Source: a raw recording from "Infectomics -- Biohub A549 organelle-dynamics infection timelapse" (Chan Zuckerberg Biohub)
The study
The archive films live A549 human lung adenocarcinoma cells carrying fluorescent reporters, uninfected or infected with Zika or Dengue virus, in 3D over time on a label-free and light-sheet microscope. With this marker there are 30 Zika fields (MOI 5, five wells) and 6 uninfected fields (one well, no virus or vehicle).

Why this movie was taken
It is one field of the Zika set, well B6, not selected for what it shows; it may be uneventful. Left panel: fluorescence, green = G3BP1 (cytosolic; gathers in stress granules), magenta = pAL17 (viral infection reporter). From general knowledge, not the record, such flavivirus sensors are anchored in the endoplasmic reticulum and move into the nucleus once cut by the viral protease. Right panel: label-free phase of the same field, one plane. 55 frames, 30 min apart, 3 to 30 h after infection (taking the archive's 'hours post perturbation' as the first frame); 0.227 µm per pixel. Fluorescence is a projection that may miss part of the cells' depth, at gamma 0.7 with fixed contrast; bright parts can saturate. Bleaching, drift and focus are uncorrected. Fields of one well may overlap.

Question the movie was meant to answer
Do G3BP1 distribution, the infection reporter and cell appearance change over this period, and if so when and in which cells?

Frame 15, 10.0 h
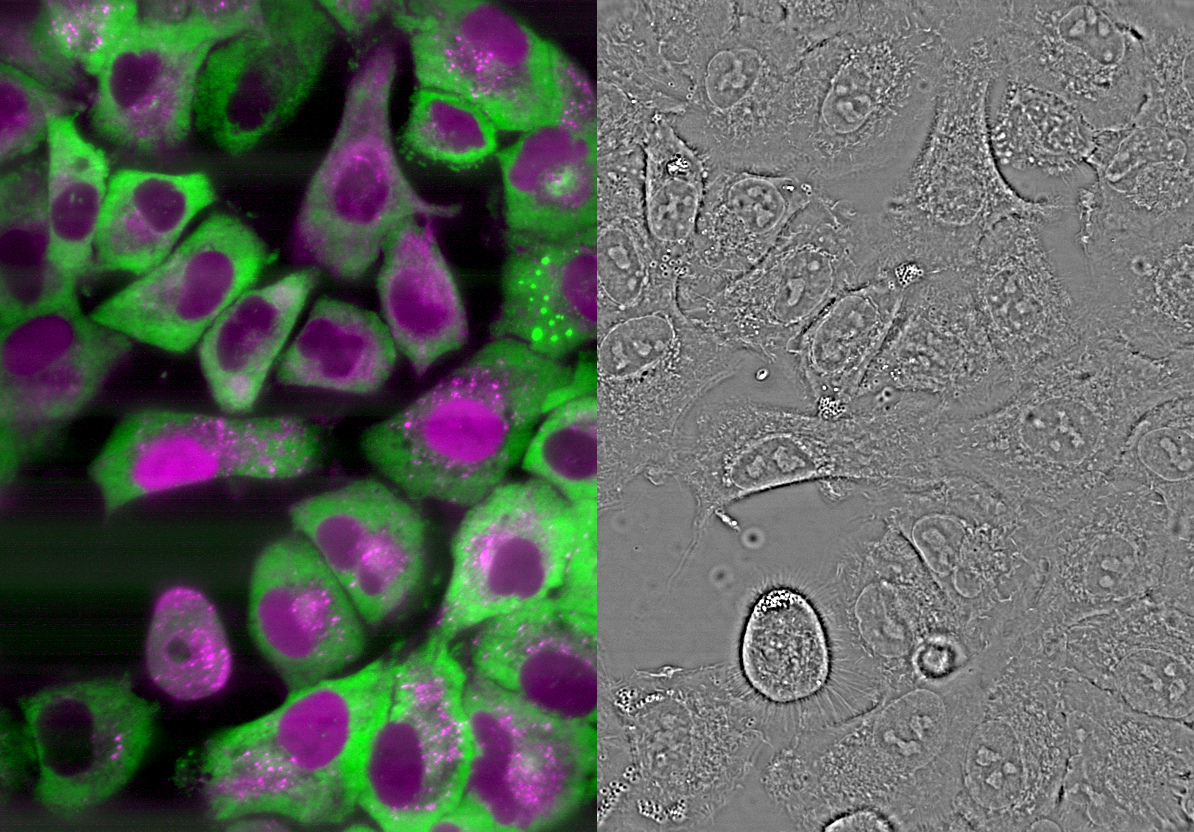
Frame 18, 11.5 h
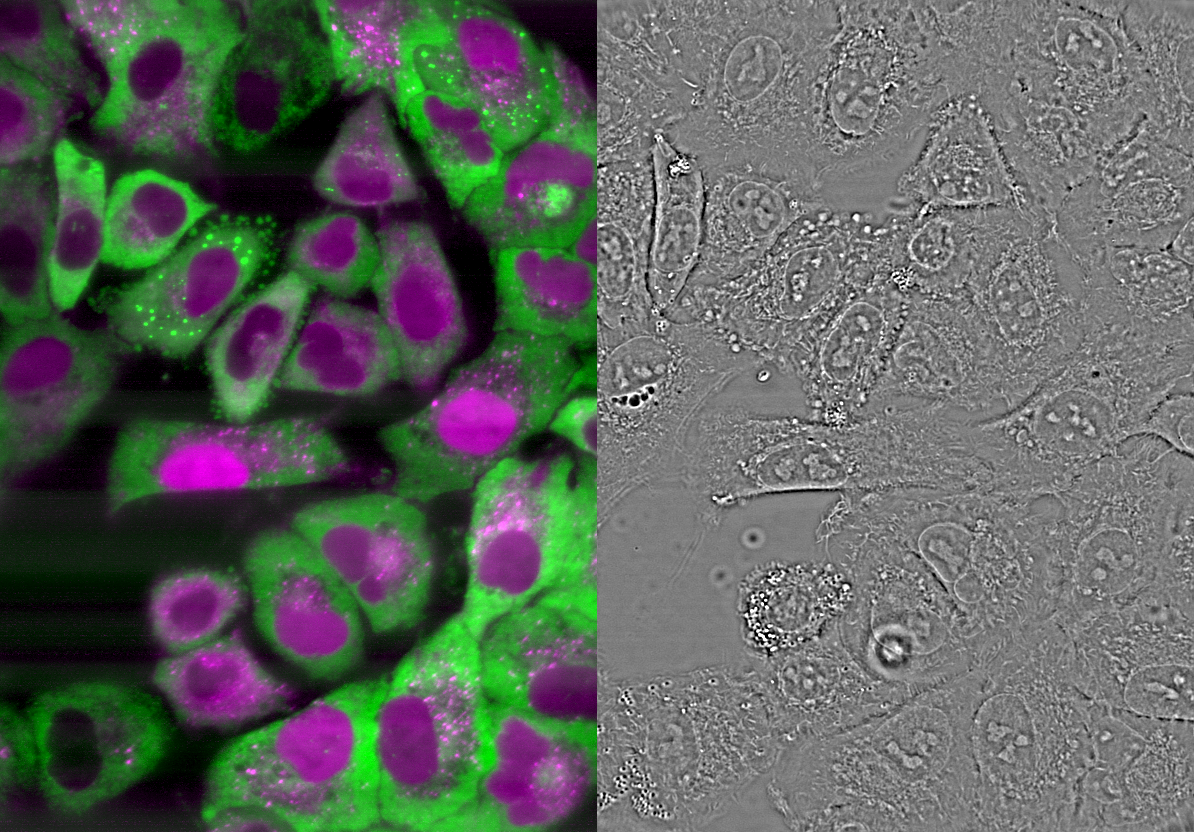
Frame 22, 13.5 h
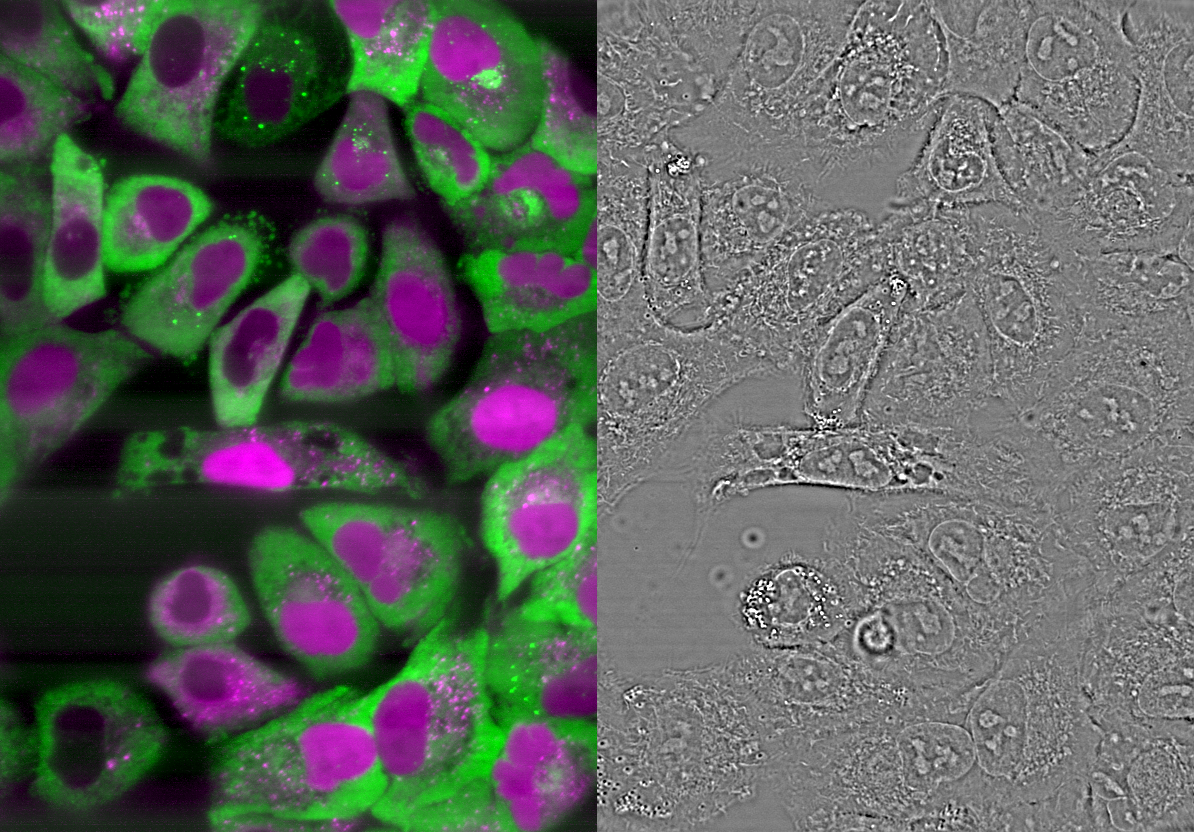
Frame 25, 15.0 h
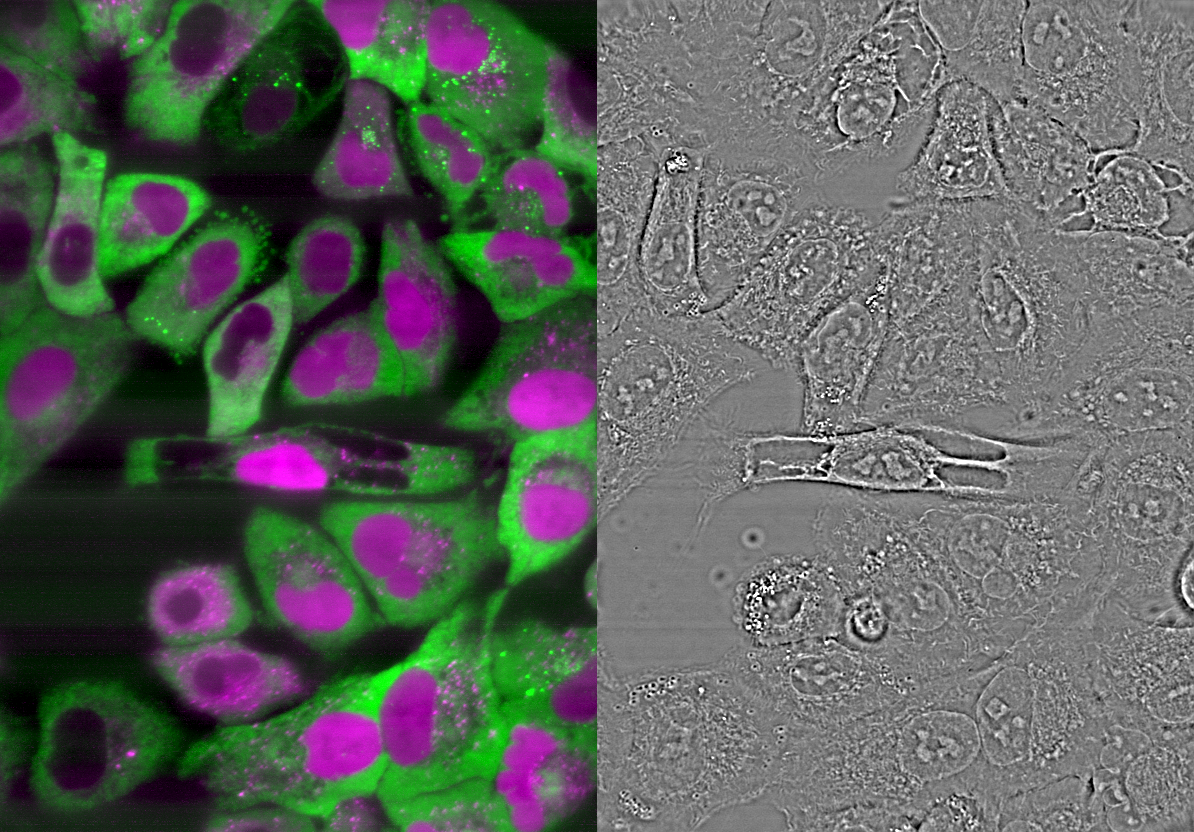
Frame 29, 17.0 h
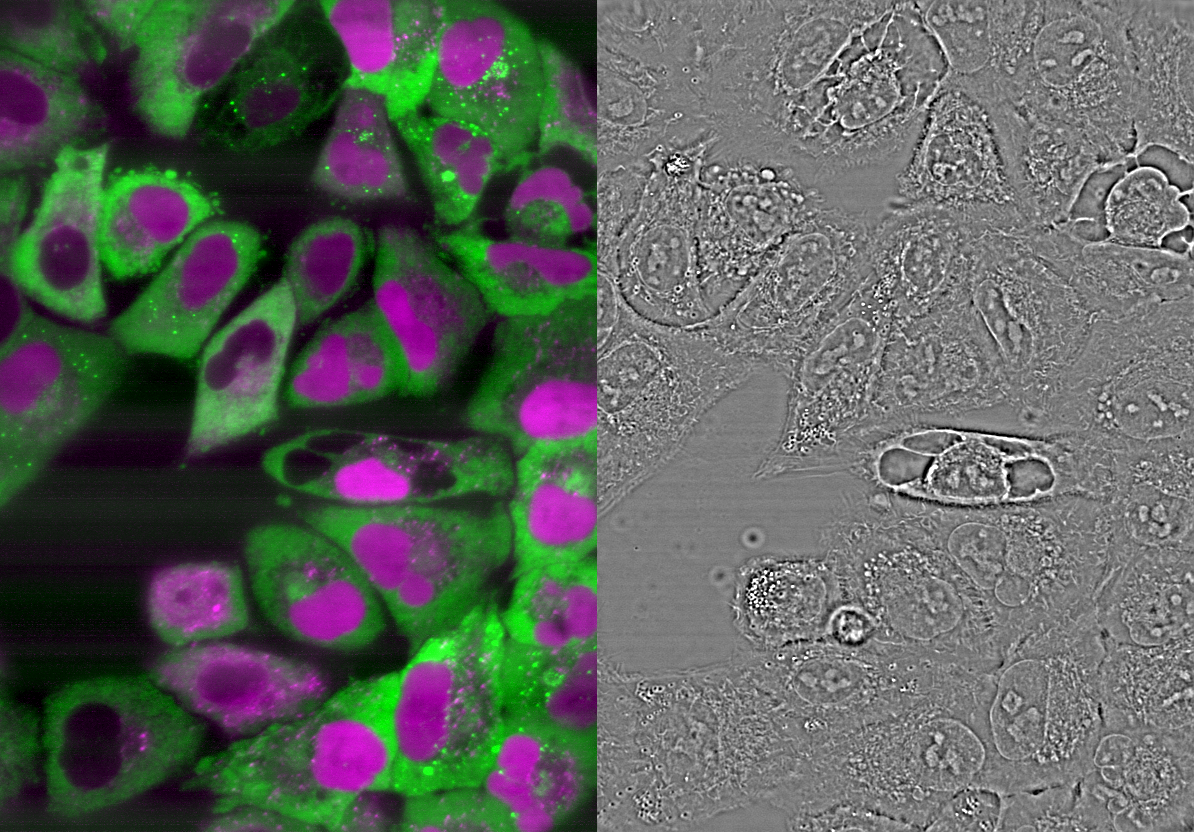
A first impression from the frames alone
G3BP1-rich, often ring-like patch in a nuclear hollow. Seen: G3BP1 gathers in one compact patch against reporter-filled nuclei that are indented around it. In the upper-right daughter it looks ring-like and persists for about 13 h, even while vacuoles open and collapse around it. Established: Zika builds ring-shaped perinuclear replication compartments, and G3BP1 collects with viral dsRNA. Inference: the patch may be a live readout of the replication compartment, which would allow its birth and lifetime to be timed against protease activity in single cells. An aggresome of tagged protein is the main alternative.

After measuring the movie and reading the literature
Stress-granule protein gathers beside nuclei in Zika-infected cells
In some Zika-infected lung cells (about 20 found, in four of four infected wells viewed, and none in two uninfected fields of one well) the stress-granule protein G3BP1 collects into a compact clump beside the nucleus, plausibly where the virus gathers its replication membranes, though no viral marker was imaged.

No viral, membrane or aggresome marker was imaged, so what the patch is remains untested; what follows is its appearance and timing.

G3BP1, normally spread through the cytoplasm, can collect into one compact patch several microns wide beside the nucleus. All three of the first reader's cells have it. In the upper-right daughter it lasts from 10.0 to 22.5 h, shortly before the cell fragments, with partial fading near 14-15 h; in the tapering cell from about 22.5 to 28 h; in the top cell from about 25 h to the end. The dark centre is reliable only in the top cell, and notched nuclei occur in uninfected cells too.

Patches go with infection: 24 of 96 shuffled candidate tracks in four Zika wells, about 20 cells, against 0 of 48 in two fields of one uninfected well. They are a minority state: of 36 reporter-positive nuclei at 17.5 h, about 5 had a clear patch, up to 11 with faint ones.

Could the projection make them? Thickness would raise both channels alike. Reporter is raised in patches, 1.7-fold, so thickness or extra membrane may contribute, but green is raised 3.6-fold and exceeds reporter in 24 of 24. In 78 uninfected juxtanuclear zones reporter is raised 2-fold and green not at all. Patches were chosen on green, so the comparison is partly circular, but the controls show that a thick, reporter-rich zone does not suffice.

The likeliest explanation, inferred from print, is G3BP1 at the clustered replication site. Fixed Zika-infected Huh7 cells show G3BP1 with dsRNA (PMC6613768), and in A549 replication vesicles cluster at the centrosome in an aggresome-like cage (PMC13288479). Compartment and aggresome may be one place. Against a simple compartment marker: most reporter-positive cells lack a clear patch, and reporter zones in Zika movies mostly lack green. A virus-free aggresome, or condensed granules or viral RNA (PMC10830107), stay live; a D5 patch dispersed into granules and a C6 patch faded.

The proposed use, timing compartment birth against protease, came out against. Among six cells followed, nuclear reporter was high hours earlier in two, raised shortly before in one, about coincident in one, and still rising in two.

The record has no paper, and none was found. What is left as new is the live onset, lifetime and dispersal of a known association, in these five movies only.

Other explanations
1. Aggresome of misfolded or tagged G3BP1 without viral components (about 18%). For: shape, juxtanuclear site, minority of cells. Against: none in equally bright uninfected cells; present in a dim cell, D. Untested: ubiquitin, HDAC6, vimentin.
2. Coalesced stress granules, RNase L bodies or viral RNA condensate at the centrosome (about 17%). For: granular mesh in several patches, dispersal into granules in one D5 cell, granular look in A at frame 25; A549 is reported to make RNase L bodies in response to dsRNA. Against: a smooth micron-scale patch coexists with separate granules in one cell.
3. Projection or thickness (about 5%). For: reporter raised in patches too (median 1.66-fold). Against: a thickness change raises both channels alike, but green/reporter enrichment has median 2.1 in patches and 0.55 in uninfected juxtanuclear zones; in A the patch precedes the vacuoles.
4. Bleed-through or saturation: possible for the whitish look of C and E; not in A, unsaturated, where patch magenta falls 0.37 to 0.18 while green rises from 0.56 to 0.75 between frames 15 and 21, though not at every frame.

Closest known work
Nearest: PMC6613768 (opened): in fixed Zika-infected Huh7 cells at one day, G3BP1 strongly colocalises with dsRNA (Fig. 5A), partly with NS5, and is in isolated replication complexes. Same protein and virus; differs: other cell line, one time point, no lifetime or order.
PMC13288479 (opened in passages): Zika and West Nile replication vesicles cluster at the centrosome of A549 in an aggresome-like vimentin cage. Same cell line and site; its G3BP1 stain (Fig. 2J) is West Nile, fixed, read as stress granules. That panel could show a similar patch but could not be viewed.
PMC10754076 (opened in passages): live Zika ER clusters converge into perinuclear compartments; ER marker, G3BP1 not mentioned in the passages returned.
PMC10830107 (opened in passages): G3BP1 condenses Zika and West Nile RNA, correlating with disrupted replication organelles; G3BP1 is excluded from the SARS-CoV-2 organelle.
PMC9640912 (abstract only): protease-released nuclear reporter with ER marker in dengue.
PMC13517270 (abstract only): Zika NS3 drives a compartment-like structure by the nucleus.
Left as new: live onset, lifetime and dispersal of the G3BP1 patch, and its variable order with nuclear reporter.

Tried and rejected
A check printed nothing (probably ran out of time). A check's contrast detector and a check's isolation score did not separate Zika from control (a check at 0.6: 420, 266, 231, 322 Zika hits v 328, 253 control), because bright cytoplasm between nuclei scores alike; shuffled visual scoring was used instead. It was green-only, by someone who had seen some frames, and granules can betray infection. One uninfected candidate (113) was called loose: it was a multi-lobed cell with a peripheral green rim and no patch. Ring shape was not supported as a general feature. Per-field nuclear-reporter medians overlap between Zika and control, and single control nuclei reached 0.8 by that mask, so nuclear reporter alone is an imperfect infection test.

